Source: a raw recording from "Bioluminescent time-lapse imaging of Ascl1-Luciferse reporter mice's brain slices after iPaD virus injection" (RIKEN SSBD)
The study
The authors injected iPaD, a lentivirus expressing Plagl2, an shRNA against Dyrk1a and mCherry from the Hes5 promoter (active in neural stem cells and astrocytes), into the dentate gyrus of 10-month-old Luc2-Ascl1 reporter mice. Four weeks later they imaged live brain slices to follow Ascl1 expression by bioluminescence.

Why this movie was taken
It is the companion fluorescence channel, marking infected cells. It shows a 150 µm coronal slice from an 11-month-old mouse, at 37 °C in medium with 1 mM luciferin. Grey is nuclear-targeted mCherry (channel inferred from the file name and colour table). Ascl1 bioluminescence is not shown, so brightness does not report Ascl1; no control recording was available. Left: deposited images. Right: same frames with diffuse background subtracted, which can leave dark halos. Contrast is fixed; drift and bleaching are uncorrected. The dark surround is probably the field edge, and rings or discs are probably out-of-focus objects. All 121 frames are in stored order, read as time points; frame interval, real times and scale are unknown. No stimulus during imaging is recorded.

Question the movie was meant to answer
Where are the virus-infected cells in the slice, and do their positions or mCherry signals change during the recording?

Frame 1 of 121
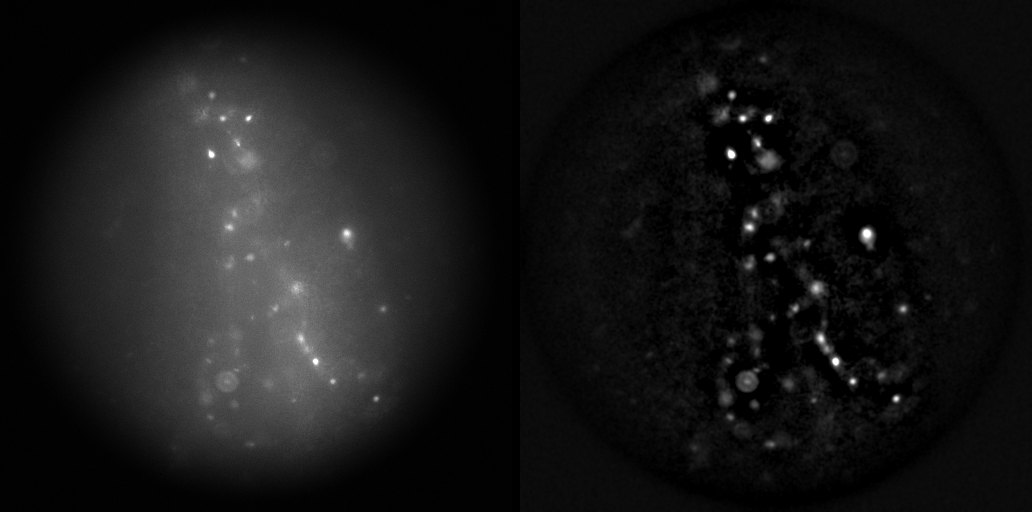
The slice holds a piece of aging dentate gyrus in which scattered cells have taken up iPaD and switched on its Hes5 promoter, filling their nuclei with mCherry. In the adult dentate gyrus, neural stem cells sit in the subgranular zone, beneath the granule neurons, and most are quiescent. From other work, leaving quiescence needs the proneural factor Ascl1. How resting cells keep it low is debated: Notch-driven Hes factors can repress the gene, but many quiescent cells still transcribe it and destroy the protein instead (PMC6805120). With age, loss of Plagl2 makes the Ascl1 locus less accessible (PMC10453598); iPaD aims to reverse this by raising Plagl2 and lowering Dyrk1a. The companion bioluminescence channel follows Ascl1; this one shows which cells carry the virus and whether they stay put.

Four weeks after injection, the infected population is sparse and uneven. Many labelled nuclei lie along an elongated band, and a short chain of them runs obliquely beside it, with a few isolated cells farther away. These rows may follow the subgranular zone, but no anatomical counterstain confirms it, and astrocytes could also be labelled because they use the Hes5 promoter. Nuclei differ greatly in mCherry, probably through viral copy number, promoter activity and depth in the thick slice. Some of the smallest spots could instead be lipofuscin, which glows in red channels and builds up with age (PMC10624656). One frame cannot show movement, division or activation.

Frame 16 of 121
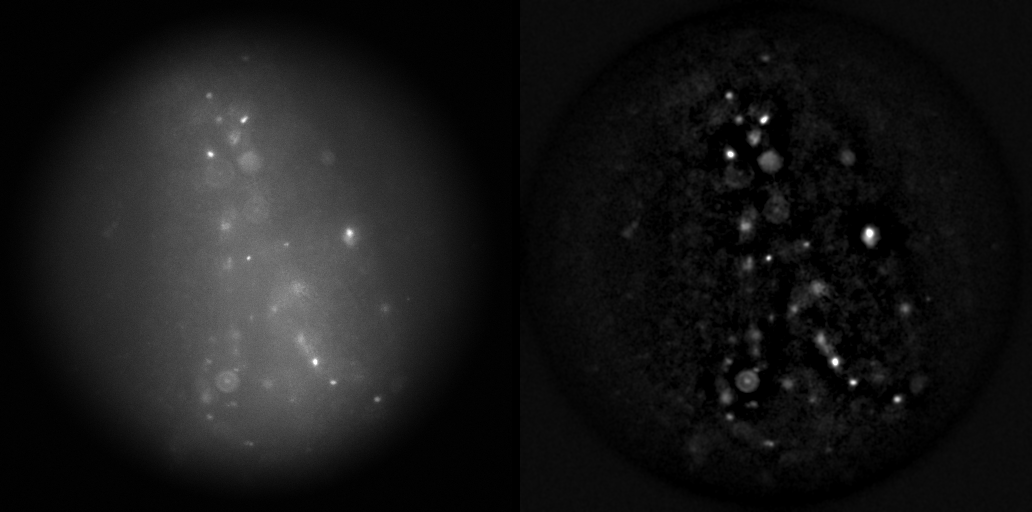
The infected cells largely hold their places, with no migration through the tissue or clear division, but many lose their compact mCherry signal: of about fourteen bright, sharp nuclei, about eight still stand out. In the upper band, several small nuclei fade; farther along, two neighbours merge into a blur while another becomes smaller and sharper. The oblique chain fades at its upper end while its lower nuclei and the isolated cell stay bright. Such uneven changes argue against uniform bleaching or a shared drop in Hes5 promoter activity as the only cause.

The isolated cell and upper band also shift slightly apart, so the slice is probably relaxing unevenly, carrying some cells out of the focal plane. A fading nucleus could instead have lost membrane integrity, and a sharpening one could be condensing in a dying cell; a single plane cannot separate these. Other bodies already move independently of the tissue: a ring-like disc beside the mid-band shifts about, another appears beside the upper band, and a ring off the band tightens to a compact disc late in the interval. Nearby nuclei do not follow, so these bodies are changing their own position or depth.

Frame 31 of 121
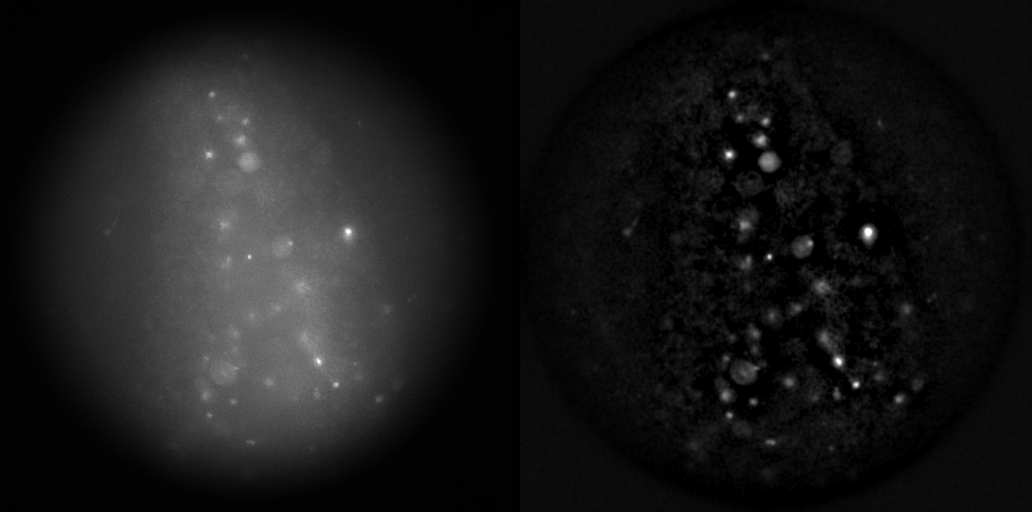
Most infected cells remain anchored: the band, oblique chain and isolated bright cell persist, with only small, unequal shifts. Upper-band nuclei go on losing signal; one of the brightest in the top row falls to about a third of its frame-16 contrast and its bright neighbour by about a third, while the isolated cell is nearly unchanged. No nucleus clearly divides.

The mobile bodies become easier to follow. The disc beside the mid-band leaves it and becomes smaller and brighter beside a stationary spot. Another disc appears beside the chain and drifts away from it; where it was heading, a compact bright body then appears and turns two-lobed. If these are the same object, the broad discs are defocused images of small bodies, and the two lobes are more likely a tumbling or paired particle than a dividing cell. Nearby nuclei barely move, so slice drift cannot explain this. The bodies are probably debris or detached cells loose at the slice surface, or motile microglia; migrating neural stem cells are less likely.

The ring off the band spreads into a ring again, so its tightening was reversible. The lower ring broadens slightly and dims, as if moving out of focus.

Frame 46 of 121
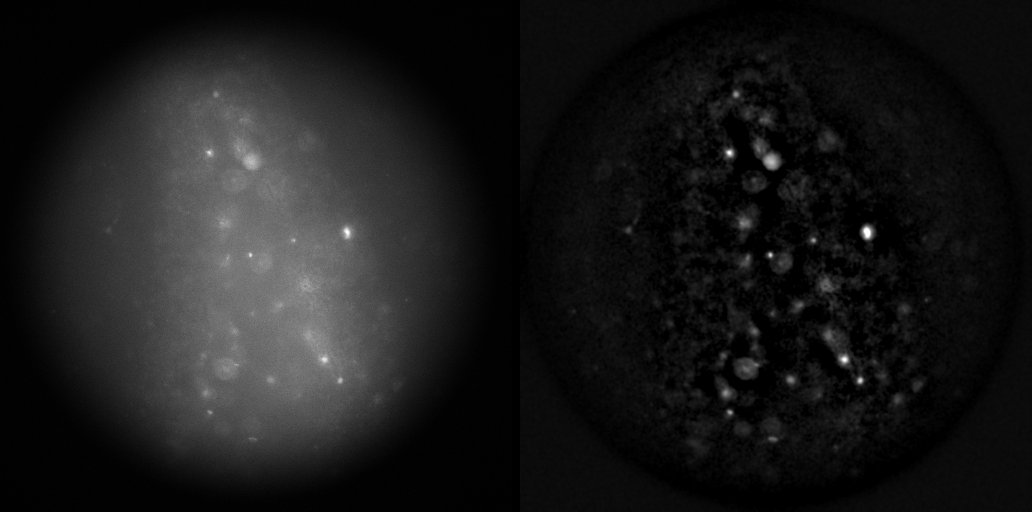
The infected cells stay rooted in the tissue while the mobile body beside the band reverses course. It leaves the stationary spot it had reached, shrinks briefly, then jumps back toward the band and lingers as a broad, faint disc beside a second spot. Its earlier move away was therefore not sustained migration. Both spots hold still as it passes, so it probably lies at another depth: a loose cell or debris at the slice surface, or a motile phagocyte carrying mCherry. Purposeful migration of a neural stem cell now looks less likely still.

In the upper band, one sharp nucleus blurs into an elongated patch against its disc-shaped neighbour, which later tightens and brightens; this looks like a change of focus rather than division or fusion. The oblique chain's lower nuclei shift together by a small distance and dim, while the isolated bright cell hardly moves, so the slice is probably still deforming locally. Fading of several small nuclei near the chain could reflect this, bleaching or cell decline.

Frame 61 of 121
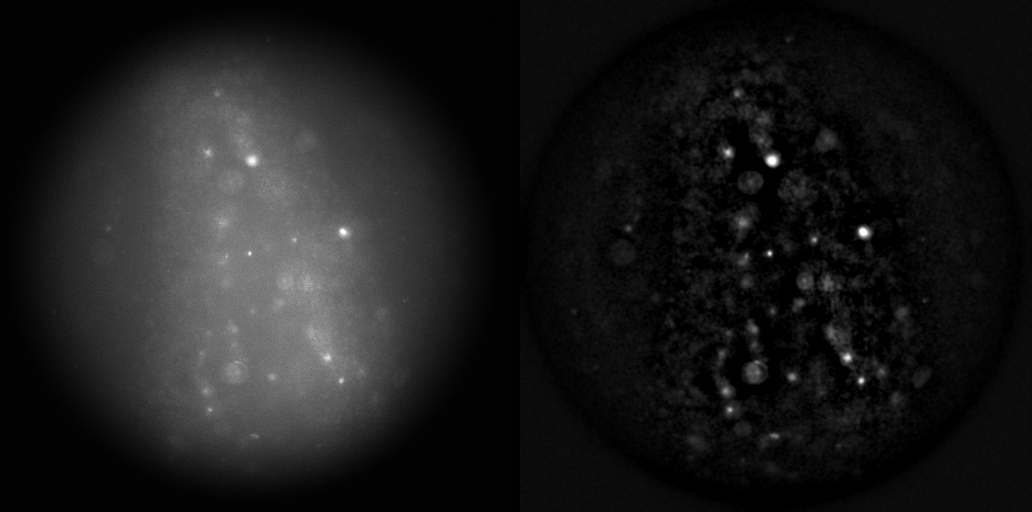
The slice keeps its infected cells in place while loose or motile bodies move independently of them. The disc beside the mid-band makes a short excursion, returns to its bright stationary neighbour, then works toward the upper end of the oblique chain in uneven, partly reversed steps. Another faint disc appears outside the band and shifts about. Such movements, unshared by nearby nuclei, fit a phagocyte or a body pushed around by medium at the slice surface; without a time scale, speed cannot decide between them.

The lower ring also slides sideways, overlapping a small projection that stays almost still. It is therefore probably a separate, out-of-focus body, and its changes are weak evidence about slice deformation or nuclear condensation.

In the upper band, the disc-shaped nucleus tightens into a bright, compact one as its neighbour fades. Its core signal roughly doubles while the total over a wider area hardly changes, so its mCherry is being gathered rather than made: refocusing is simplest, and condensation in a dying cell remains possible. The isolated cell goes from elongated to rounder. Diffuse fluorescence across the field is now about a quarter above the start, perhaps from tissue autofluorescence, the medium or released mCherry. No infected cell clearly divides.

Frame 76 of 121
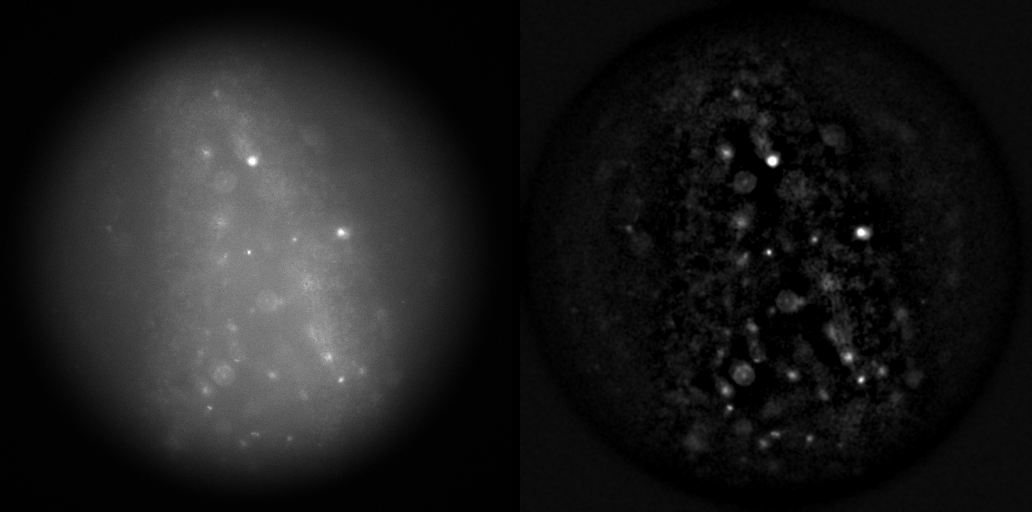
The infected cells keep their places, while several rounded bodies wander independently of them. The mobile disc leaves the upper end of the oblique chain, swings back toward the band, then settles against a small stationary spot, where it only jitters. Its earlier approach to the chain was another reversible excursion. The lower ring slips away from its fixed projection after looking like two overlapping rings for about ten consecutive frames; it then ends as one round disc. That is too long for blur within an exposure, so two bodies probably overlapped, or one changed shape; two separate daughters never emerge.

These discs share a similar ring-like form and size, which suggests small bodies defocused at a similar depth, probably near a slice surface. Because they do not move in unison, simple bulk flow fits poorly; motile phagocytes remain possible, as does loose debris jostling separately. Phagocytes would not need engulfed mCherry to be visible, since microglia of aging mice carry lipofuscin that glows in red channels (PMC10624656).

Near the lower edge, faint discs sharpen into small spots, probably coming into focus. The few nuclei still bright keep their mCherry, but most upper-band nuclei that faded earlier have not recovered.

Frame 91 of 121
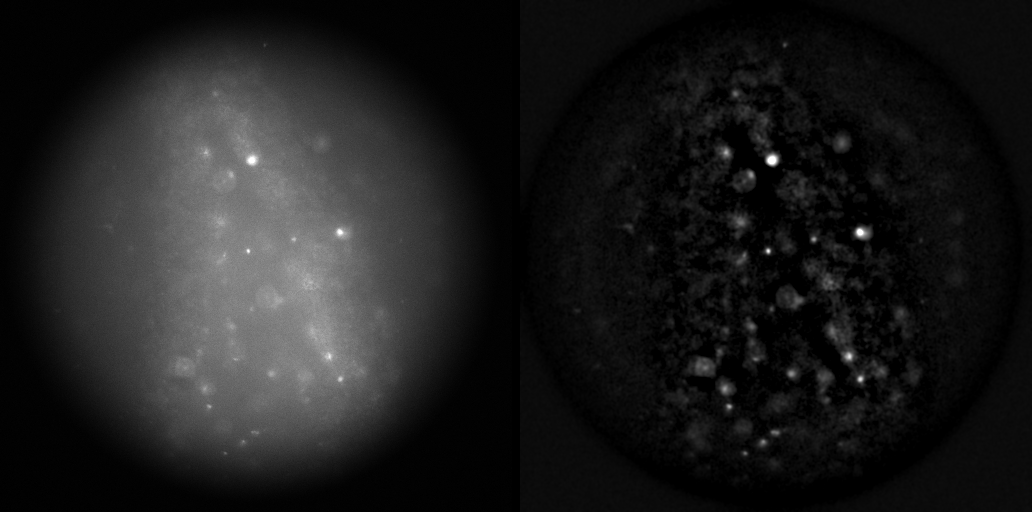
The infected cells in the band and oblique chain stay anchored, while the loose or motile bodies keep making short, reversible excursions. The mid-band disc leaves its stationary neighbour, drifts a little toward the upper band, lingers, then returns. The lower ring moves outward in steps, leaving its fixed projection behind. It stretches, briefly becomes a compact bright disc as if nearing focus, then looks doubled and finally squared off over several consecutive frames, which suggests overlapping bodies; one plane cannot exclude real shape change.

In the upper band, a small bright spot appears below the faint ring-like disc that lies beside the compact bright nucleus. Within a few frames it crosses to the opposite edge, then stays there and slowly dims. The disc hardly moves, so this is probably a separate compact body passing above or below it, or material shifting within a phagocyte. The compact nucleus next to it is unaffected.

The few brightest nuclei keep their mCherry, with no clear division, so the bodies' wandering says little about stem-cell migration.

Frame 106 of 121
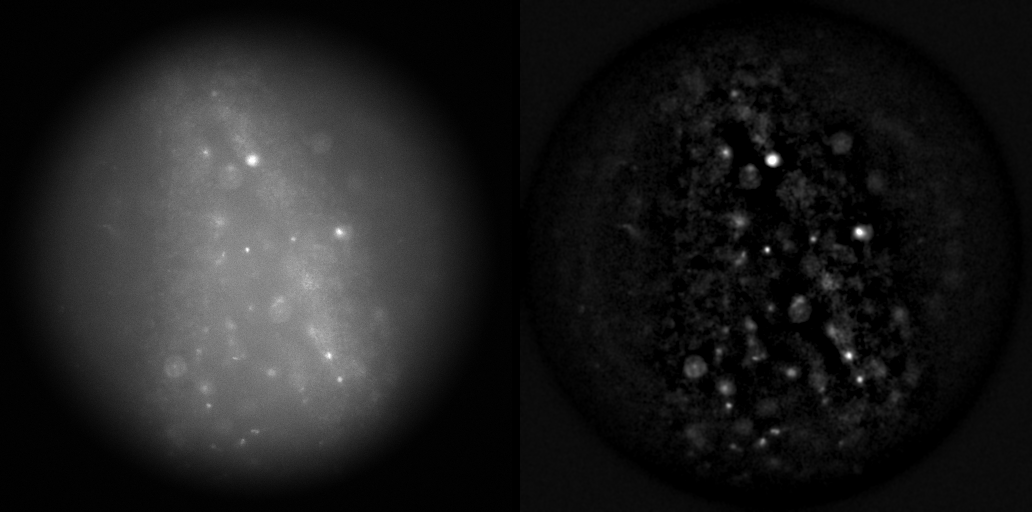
The infected cells keep their places, and the loose or motile bodies stay in their own neighbourhoods. The mid-band disc circles its stationary neighbour, pulling clear only briefly: the spot lies at the disc's edge, then inside it, then at the opposite edge, then inside and finally at another edge. Because the spot barely moves, it is probably a fixed cell or particle at another depth, not cargo carried by the disc. Staying so close could mean a phagocyte probing a target or debris tethered at the slice surface; the frames cannot separate these.

The lower ring drifts outward, slows and becomes one round disc; no second body separates from it, so division is not supported. In the upper band, the spot on the faint ring-like disc keeps dimming, and the disc itself shifts toward it, so that the spot becomes briefly indistinct. This weakens the idea of material moving inside a phagocyte.

The few nuclei still bright hold their mCherry steadily, so the early losses are not continuing at the same pace. What Ascl1 is doing in these cells remains unseen here.

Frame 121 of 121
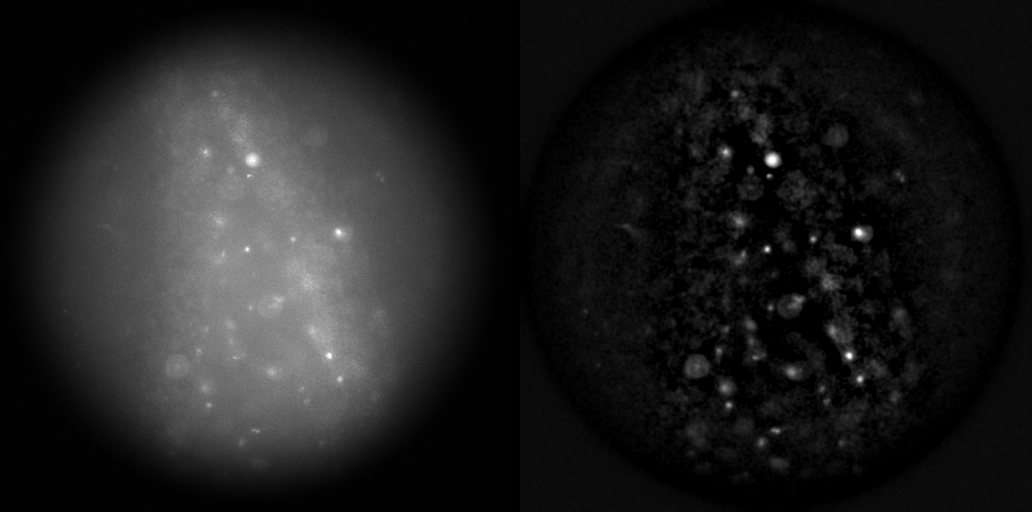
The infected cells end the recording in the same arrangement, the band and oblique chain, while the wandering bodies stay local. The disc near the chain's upper end swings around its fixed spot, leaving it at the disc's edge. Beside the brightest nucleus, another disc slides away from a small spot and dims, leaving the spot separate and in place. Both cases favour fixed cells or particles with a second body moving at another depth; a probing phagocyte and tethered surface debris remain open.

Outside the band, a pair of small spots emerges from a faint haze over a few frames, then persists; these may be debris or fragments entering focus. Another spot shows up beside the brightest nucleus only in the last frame; that nucleus is unchanged, so division is unlikely.

Overall, the labelled population, probably neural stem cells and astrocytes, shows no clear migration or division. Its bright, sharp nuclei have fallen from about fourteen to about six, mostly early on, while diffuse fluorescence across the field has risen by about 44%. The rise argues against simple bleaching of everything in view, but it is not necessarily mCherry. Any Ascl1 changes in the cells that stay visible would be occurring without relocation, but this channel cannot show them.

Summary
IPaD uses the Hes5 promoter to raise Plagl2 and lower Dyrk1a in neural stem cells and astrocytes, aiming to release aged stem cells from quiescence; nuclear mCherry marks the cells expressing it. At frame 1 the infected nuclei form a sparse band, an oblique chain and a few isolated cells, perhaps partly following the subgranular zone. This layout persists to frame 121, with unequal shifts that suggest local tissue deformation.

Individual signals diverge. About fourteen nuclei are bright and sharp at frame 1, about eight by frame 16 and six by frame 61, a number that then holds. The upper chain and much of the upper band fade, while one blurred upper-band nucleus becomes compact and bright without gaining much total signal, as refocusing or condensation would produce. Several well-separated nuclei also lose roughly a quarter to a third of the signal gathered over a wider area, so bleaching, cell decline or falling expression may add to focus. Meanwhile diffuse fluorescence across the field rises by about 44%, from an unknown source.

From the first frames, faint discs move independently of the nuclei, often reversing or circling fixed spots. They may be phagocytes or loose debris. No infected cell clearly divides. Real times are unknown.

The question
The movie answers partly. Frame 1 shows where the labelled cells lie relative to one another, but without an anatomical counterstain they cannot be placed firmly in the subgranular zone. Comparing frames 1, 61 and 121, the band, lower chain and isolated bright cell keep their arrangement apart from local shifts, so long-range migration is not evident.

Individual mCherry signals do change, mostly by frame 31 for losses and by frame 61 for the nucleus that brightens. Without depth sections or a control, these changes cannot be assigned to promoter activity or cell loss. Nothing here reports Ascl1.

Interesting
1. Mobile discs dwell beside fixed spots, as near the chain's upper end in frames 69–121, where one disc wanders a path several times its net displacement. They could be microglia, visible through engulfed mCherry or the lipofuscin that gathers in them with age (PMC10624656), or loose debris; in injured hippocampal slice cultures microglia do migrate and clear dying cells (PMC3398896). A compact, two-lobed body that appears where a disc had been heading (frames 29–36) favours small particles. Confidence that they move separately from the tissue is high; that they are microglia, low. Two-colour imaging with a microglial reporter, with and without microglial depletion, would test this.

2. Upper-band nuclei change differently: some fade early while a neighbour becomes compact, and diffuse fluorescence climbs throughout. Some infected cells may be dying or leaking mCherry, though refocusing plus rising autofluorescence is simpler. Confidence in cell death is low. Repeated z-stacks with a death dye, a constitutive nuclear label and an uninfected slice would separate these.

3. The lower chain and the isolated bright cell approach the same side-to-side position, their sideways gap shrinking by about two-thirds between frames 1 and 121, while fixed landmarks draw together by about 4% along the band. Uneven slice relaxation is likely (moderate confidence); slow cell movement is possible. Tracking uninfected nuclei or fiducial beads would show whether the surrounding tissue moves too.

